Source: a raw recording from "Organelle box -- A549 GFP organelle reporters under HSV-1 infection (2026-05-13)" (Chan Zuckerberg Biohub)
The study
Live human A549 lung adenocarcinoma cells, each well carrying one GFP organelle marker, were left uninfected or infected with mCherry-tagged herpes simplex virus 1 (HSV-1) at MOI 3 and imaged by spinning-disk confocal.

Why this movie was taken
It is one of 8 uninfected control fields (well D2) for the MAP4 marker, to compare with 16 infected fields (well C2). The collection was made to record organelles, cell shape and nuclei over infection; this field was not chosen for any event. Top left: GFP-MAP4, marking microtubules (maximum projection, may not span the whole cell depth). Top right: label-free phase, reconstructed from brightfield, one plane. Bottom left: viral mCherry, which fills infected cells, one plane; this well is the no-virus control. Bottom right: Hoechst (DNA), one plane. There are only 8 frames, 3 h apart, 0 to 21 h after virus was added to the infected wells; cells can move, divide or detach unseen between frames. 0.352 µm per pixel. Fluorescence is shown at gamma 0.7 with fixed contrast, and the brightest parts can saturate. No bleaching, drift or focus correction. Fields of one well may overlap and are not independent replicates.

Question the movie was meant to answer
Without virus, what do the microtubule marker, cell outlines, nuclei and mCherry channel look like over 21 h, and does anything change?

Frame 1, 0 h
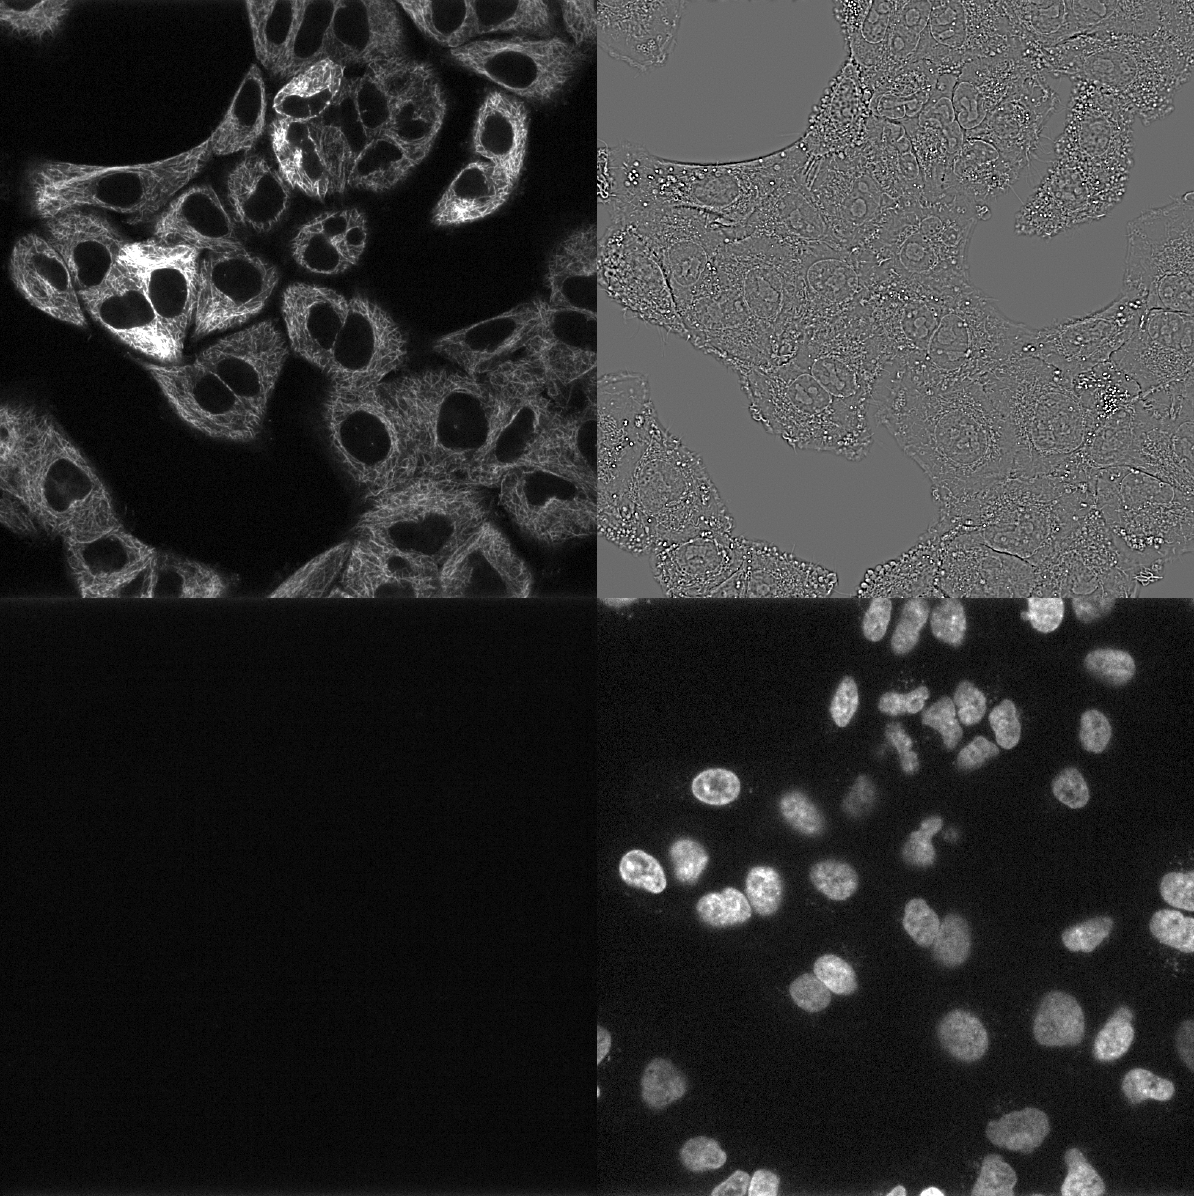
These A549 cells, derived from lung adenocarcinoma, are in interphase and attached in epithelial islands with bare substrate between them, so they have room to spread and divide. MAP4 binds along the microtubule lattice and stabilises it, so GFP-MAP4 reports polymer that carries organelles and supports cell shape. In other work, incoming HSV-1 capsids ride dynein along these tracks to the nucleus, and infection later reorganises the array. This uninfected well shows how much the array, nuclei and outlines change through growth alone.

At 0 h, MAP4 filaments form dense meshworks around the nuclei and reach the cell margins, running more parallel in elongated cells. The nuclei exclude MAP4, leaving dark ovals that match the Hoechst signal. A few cells are far brighter, probably from higher reporter expression rather than more microtubules. I see no clear spindle or condensed chromosomes.

Nuclear shape already varies without virus: several nuclei are lobed, some lie paired within what looks like one cell, and one small cell has several MAP4-free compartments beside a lobed nucleus and a small DNA body, suggesting an earlier division error. Phase shows flat cells with granules, probably vesicles or lipid droplets. Viral mCherry is at background, as expected.

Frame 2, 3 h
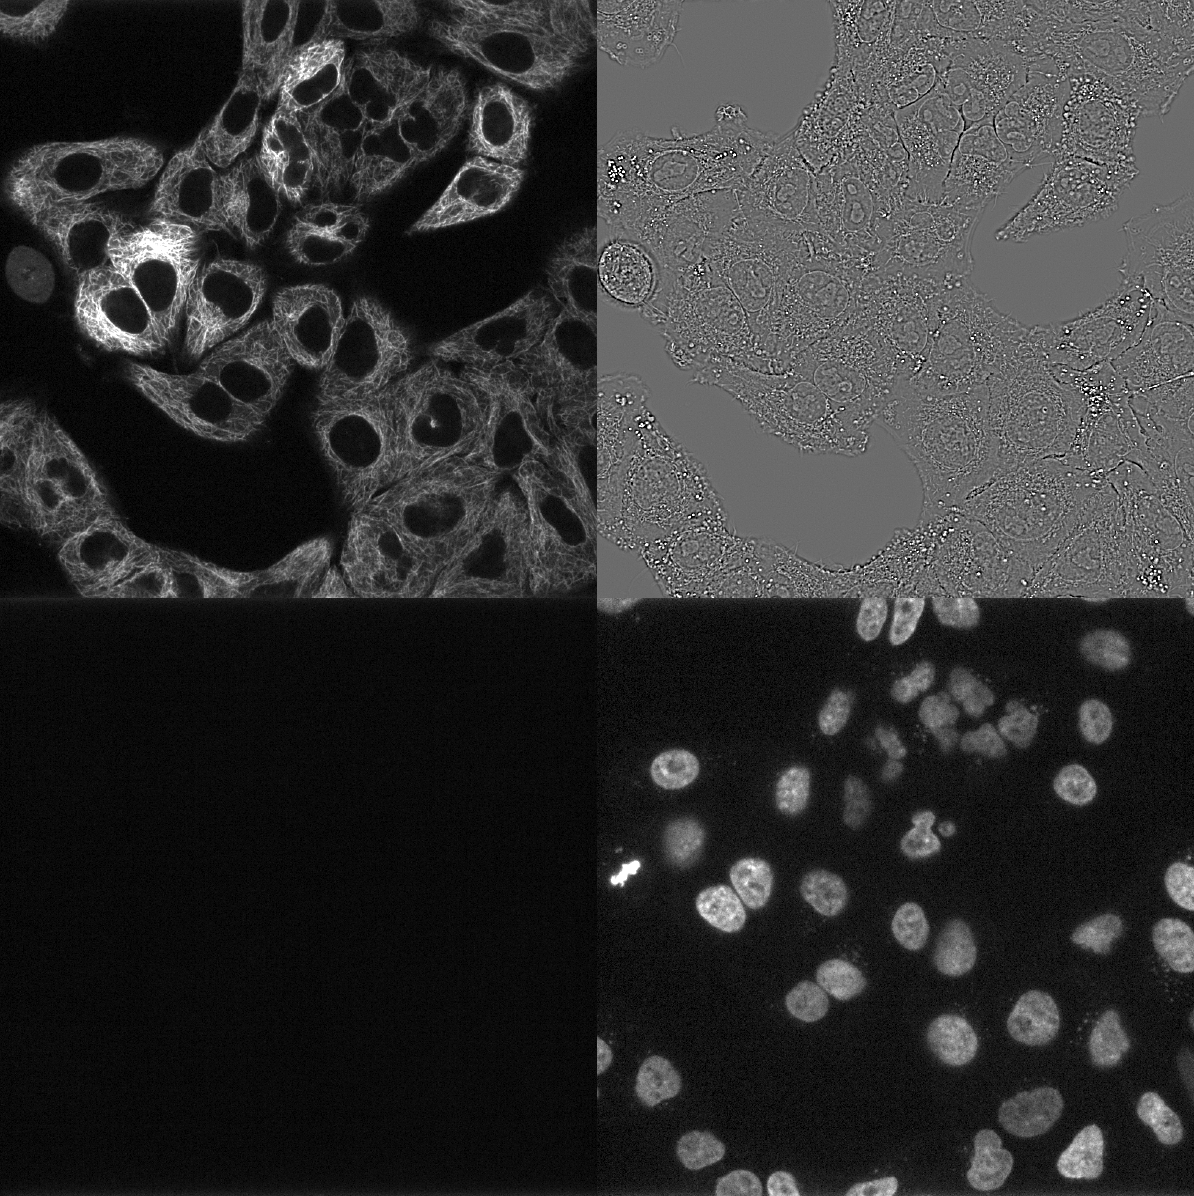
One cell at the island's outer edge has entered mitosis: it has rounded up in phase, and Hoechst shows its DNA compacted into a bright, irregular bar, consistent with prometaphase or metaphase. It is probably the cell whose flat interphase nucleus lay there at 0 h. Its MAP4 signal is now a dim, diffuse disc with no resolved spindle. In other work, CDK1 phosphorylation loosens MAP4 from microtubules in mitosis, but the rounded cell may also rise above the imaged depth.

Elsewhere, interphase arrays persist while cells migrate and reshape. The elongated cell bordering the upper gap has shortened and its nucleus has moved outward, and cells below have extended into a continuous margin along the lower gap. Some nuclear pairs I placed in one cell now show clear boundaries between them, so those were neighbours or separating daughters. The small DNA body persists, supporting a micronucleus, and clustered nuclei remain lobed. Viral mCherry stays at background, so none of this needs virus.

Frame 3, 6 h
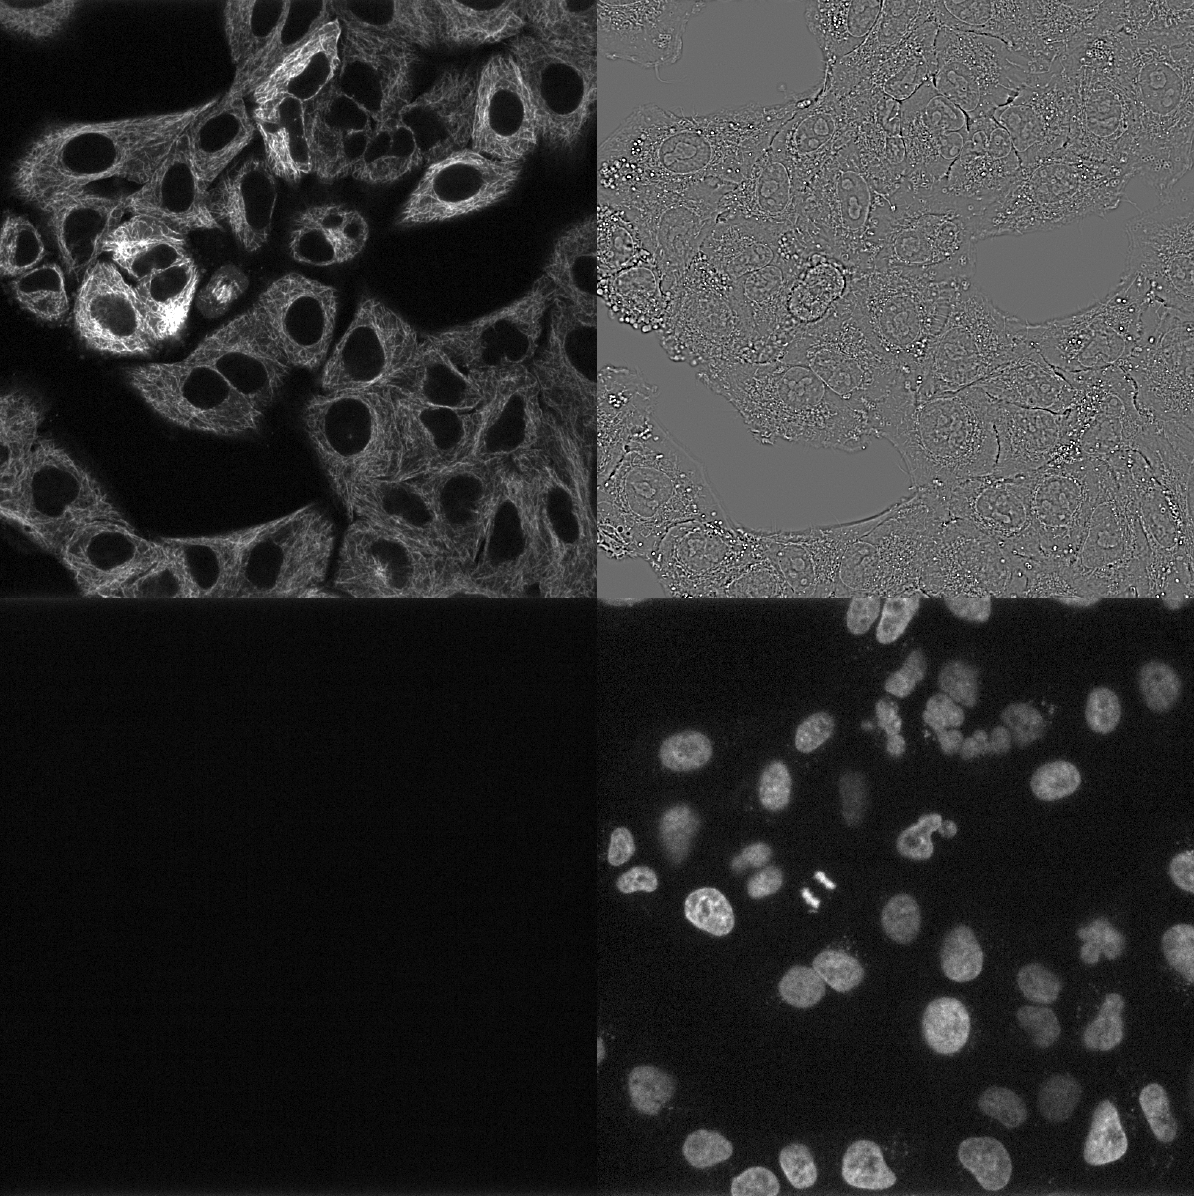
The population is proliferating. The cell that was in mitosis at 3 h has divided: two small daughters with compact nuclei, one kidney-shaped, sit in its place, each with a rebuilt MAP4 network. Beside the brightest cells, another is in anaphase, its Hoechst signal split into two short parallel bars about 8 µm apart. It is probably the cell that had an indented interphase nucleus nearby at 3 h.

MAP4 marks filament bundles in the anaphase spindle, while the surrounding cytoplasm stays diffuse. In other work, falling CDK1 activity at anaphase lets MAP4 rebind microtubules; the contrast with the dim 3 h cell fits that, though their imaged depths may differ.

One very bright cell and two large-nucleus cells in the lower island probably also divided unseen, since pairs of smaller nuclei replaced single ones. One wedge-shaped nucleus has become lobed, and the micronucleus now abuts its neighbouring nucleus. The three main gaps between islands have together lost about a fifth of their area since 3 h, as margin cells spread into them. Viral mCherry remains at background.

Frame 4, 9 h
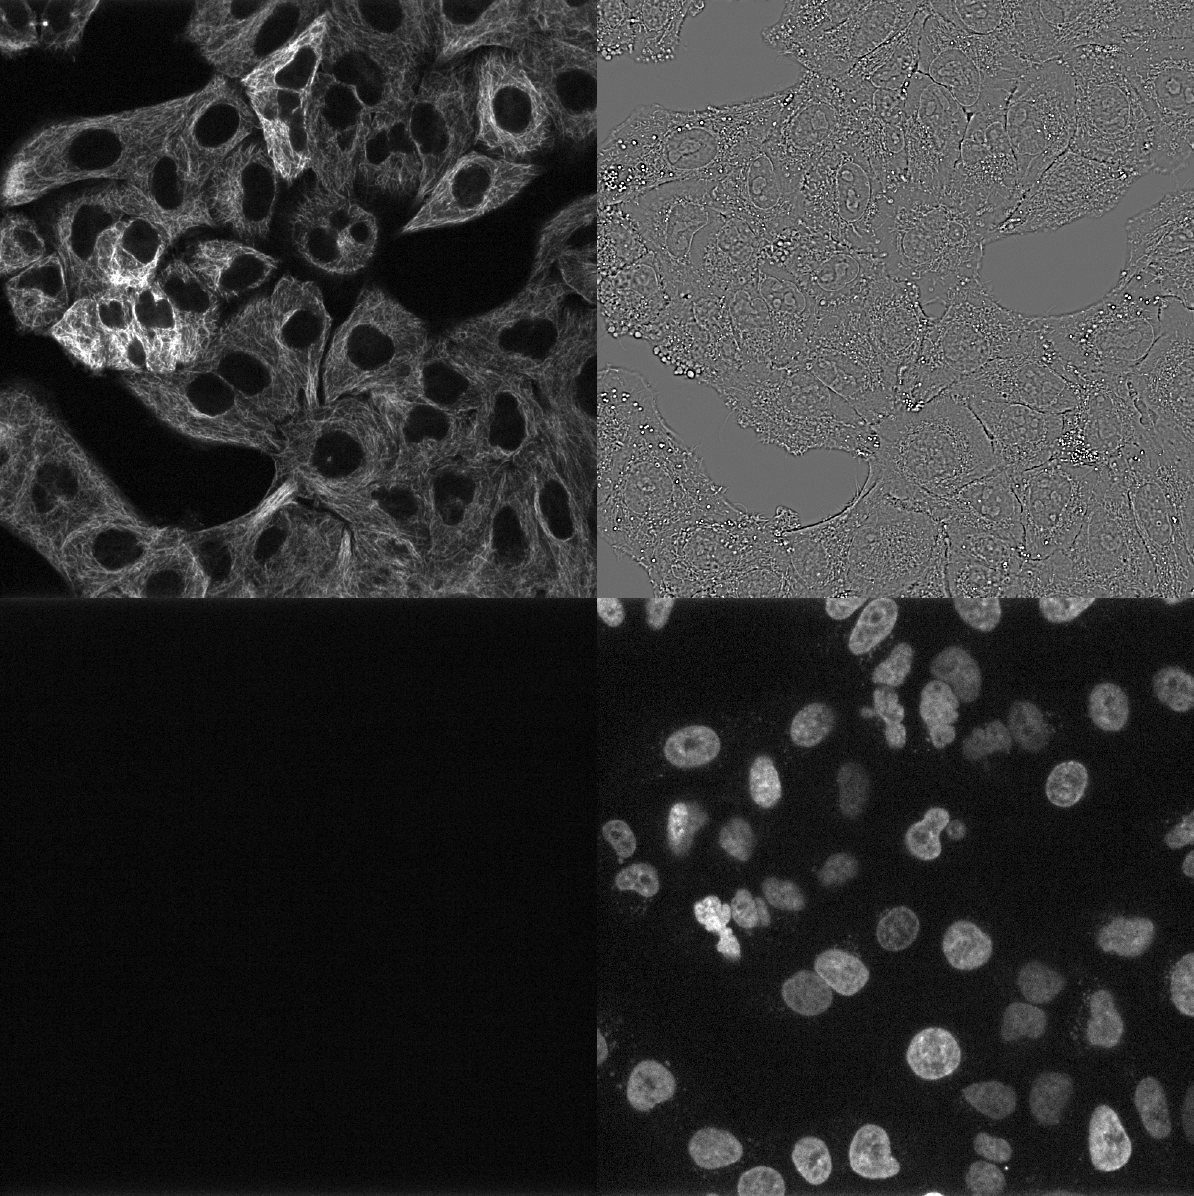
The anaphase cell has returned to interphase. Two nuclei about 21 µm apart now flank its site, and at least one probable daughter has flattened into a wedge with a rebuilt MAP4 network. Beyond the upper gap, two neighbouring nuclei flank a pair of intense MAP4 dots with a dark slit between them. This is the form of a midbody, so that cell has divided and abscission is probably pending.

In the brightest cluster, the large round nucleus is gone. A bright cell there holds several MAP4-free compartments filled by lobed, strongly Hoechst-stained DNA. A faulty division is likely, since a dumbbell-shaped mass holds about as much Hoechst signal as the large nucleus did, but reshaping of an intact nucleus or overlapping neighbours remain possible. In the lower island, two small nuclei replace one that had a MAP4 focus over it at 6 h, probably a centrosomal aster before an unseen division.

Cells around the lower gap have spread until the two sides meet, closing its inner end. Thick parallel MAP4 bundles line the junction and smooth concave margin, probably aligned by cell elongation and tension. The micronucleus persists, and mCherry stays at background, so this reorganisation and nuclear lobing require no virus.

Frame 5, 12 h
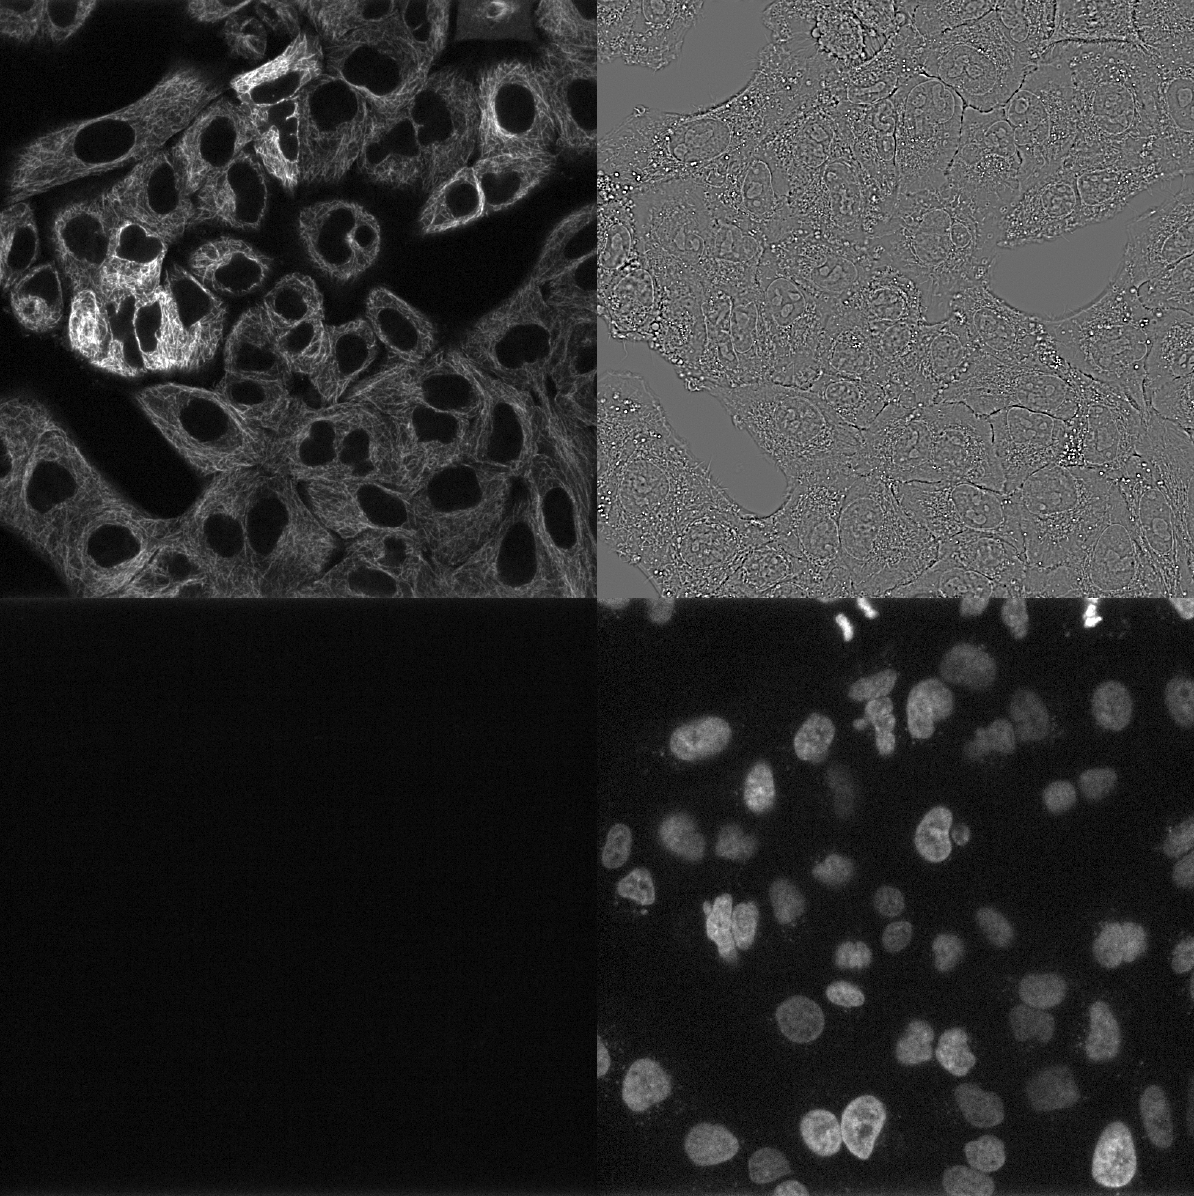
Proliferation dominates this interval. About five of roughly 50 interphase nuclei became pairs of smaller ones: one in the wedge cell beside the upper-right group and four in the lower island. That pace is compatible with the roughly one-day doubling time known for A549 (22 h in one study [PMC1368995]). The daughters already have MAP4 networks around their nuclei, so array reassembly takes less than 3 h.

Two more cells are in mitosis at the upper edge. One is in anaphase, its compact DNA bars about 10 µm apart. The other has an irregular condensed plate, probably prometaphase or metaphase, with a bright MAP4 focus in diffuse cytoplasm, consistent with MAP4 staying on the spindle after the interphase array disassembles.

In the brightest cluster, the lobed DNA is less intense, probably decondensing, which fits the suspected faulty division. The micronucleus persists beside a nucleus that has rounded into a kidney shape.

Cells keep filling the lower gap, and the thick MAP4 bundles at its former tip are gone, so they were transient. mCherry stays at background.

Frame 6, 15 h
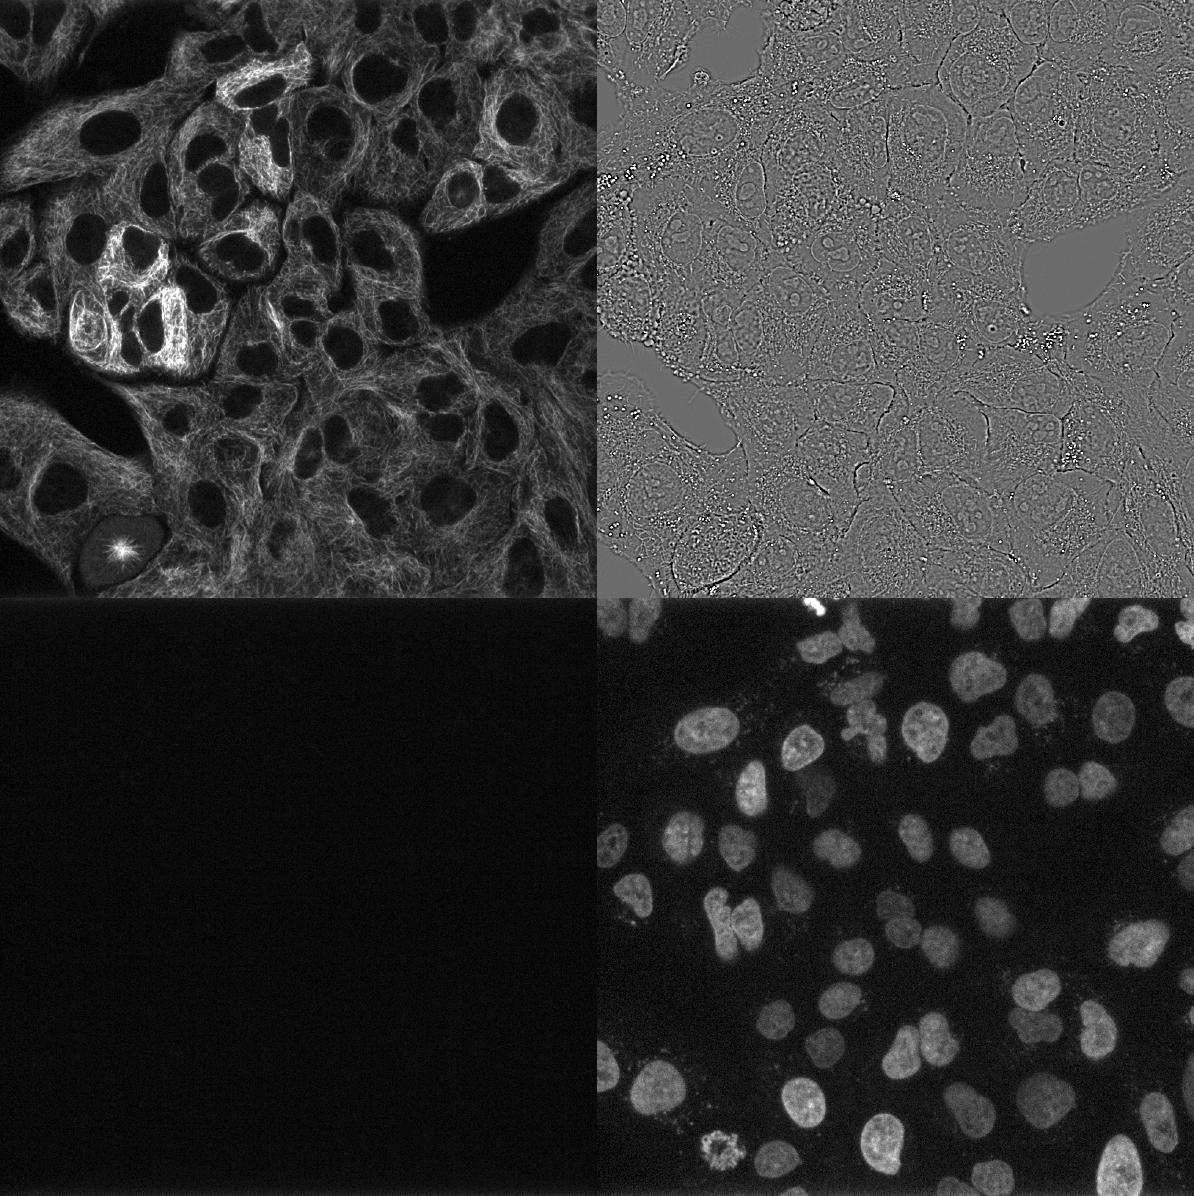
The islands are still growing by division. A cell at the lower island's outer edge, in interphase at 12 h, is now in prometaphase or metaphase: its chromosomes form a ring, and MAP4 radiates from a focus at the ring's hollow centre. This is probably a spindle seen end-on, though a monopolar spindle would look similar. Uniformly diffuse MAP4 around it supports loss of the interphase array. Another cell at the upper edge has condensed DNA.

The micronucleated cell has probably divided: two nuclei about 19 µm apart replace it and the micronucleus is no longer visible. In other work, most micronuclei persist through mitosis and 10 to 20% rejoin a daughter nucleus [PMC7502055]; this one may also lie out of plane. A large nucleus in the lower island has likewise become two small ones. Daughter nuclei have re-formed beside the earlier anaphase site, and where the condensed plate lay at 12 h, cells now have interphase nuclei and filamentous MAP4.

Cells advanced about 20 µm into the lower gap. MAP4 also fills much of the central space, but phase already showed cells there, so a deeper focus may exaggerate that spreading. mCherry remains at background.

